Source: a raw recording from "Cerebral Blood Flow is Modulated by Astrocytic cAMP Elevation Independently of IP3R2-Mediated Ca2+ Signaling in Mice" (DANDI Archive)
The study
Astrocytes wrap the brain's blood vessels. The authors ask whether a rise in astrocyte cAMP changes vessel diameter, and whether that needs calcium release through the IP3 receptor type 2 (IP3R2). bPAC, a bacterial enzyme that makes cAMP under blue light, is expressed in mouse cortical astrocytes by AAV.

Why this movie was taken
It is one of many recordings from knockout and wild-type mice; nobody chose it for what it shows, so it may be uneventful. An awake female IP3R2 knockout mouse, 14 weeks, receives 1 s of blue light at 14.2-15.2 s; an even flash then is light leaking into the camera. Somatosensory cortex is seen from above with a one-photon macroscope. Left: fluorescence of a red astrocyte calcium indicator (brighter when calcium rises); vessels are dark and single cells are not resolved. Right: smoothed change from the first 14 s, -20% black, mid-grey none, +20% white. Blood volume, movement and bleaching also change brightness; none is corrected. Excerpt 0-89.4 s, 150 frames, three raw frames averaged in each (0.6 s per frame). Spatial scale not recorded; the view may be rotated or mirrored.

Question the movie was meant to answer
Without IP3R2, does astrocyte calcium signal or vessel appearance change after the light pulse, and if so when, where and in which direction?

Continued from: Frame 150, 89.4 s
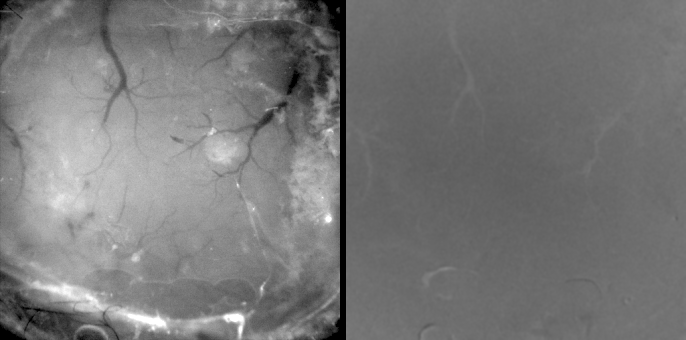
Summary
Astrocytes wrap cortical vessels with endfeet, while smooth muscle and pericytes set vessel diameter. This knockout lacks IP3R2, a main calcium-release route, and the light pulse tests whether bPAC-made cAMP acts without it.

From 0 to 13.8 s the astrocyte signal stayed near rest, while vessels turned slightly paler and darker every 3 to 5 s (pale at 4.8-5.4 and 8.4 s), the tissue following by about half a second. The 14.4 s flash was camera leak. By 15.6 s a broad excess remained, which climbed to a peak near 17 s (11% over the brightest cortex, 5% around the tree beside the round patch) and returned to baseline by about 22.8 s. This was probably a calcium rise, but indicator and arousal effects remain possible. The signal then lay mostly 1 to 3% low and sank by about 1.3% per minute, consistent with bleaching.

Dark vessel traces at 19.2-20.4 s, at least twice as strong as any before the light, did not last. The pale swings then continued, strongest at 83.4-84.0 s, when the brain also shifted. No vessel measurably changed width.

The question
The movie answers partly. The astrocyte indicator signal does rise after light without IP3R2: broadly across the cortex, peaking about 2 s after the pulse and gone 7-8 s after it (22.8 s). Four companion light recordings, three from knockouts and one from a wild type, show a smaller rise of about 3-4%, so it is tied to the light pulse rather than to chance arousal. In the two without detectable brain shift it still occurred, so movement is not required. The climb in the dark excludes simple leak, but all these mice carry bPAC, so calcium and cAMP dependence remain unproven.

Vessel appearance shows at most a brief, slight darkening at 19.2-20.4 s, probably extra blood. A weaker one occurs at about the same time in another light recording of this mouse, but not clearly in the other two knockouts. Light alone may change vessels. No lasting dilation or constriction follows; the later pale traces continue a rhythm present before the light. This movie cannot show what IP3R2 contributes.

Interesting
1. Both large vessel trees and the opposite-edge vessel swing together at about 0.2-0.3 Hz, before and after the light, and the tissue follows within a frame. Vasomotion would fit, though 5 raw frames per second could turn heartbeat or breathing into a slow rhythm. The rhythm is clear; its source is uncertain. Faster haemoglobin-sensitive reflectance imaging with pulse, breathing, pupil and movement tracking would test it.

2. The tissue border and ring sharpened during and just after the light (15.0-15.6 s), suggesting that the mouse reacted to it. Noradrenaline could then add to the astrocyte rise. Displacement is fairly certain, though tiny; a startle is a guess. This mouse's separate startle session shows no broad rise above about 1%, so startle alone probably does not explain this one. Shielding the eyes and using light without bPAC would settle it.

3. The round patch and an irregular area gained a constant three quarters of the neighbouring rise (15.6-19.8 s), although they brightened more under the blue light. Camera saturation is therefore unlikely; constant background fluorescence diluting the indicator fits, and less indicator or bPAC, or altered astrocytes, could contribute. Histology for both proteins and reactive astrocytes would help.

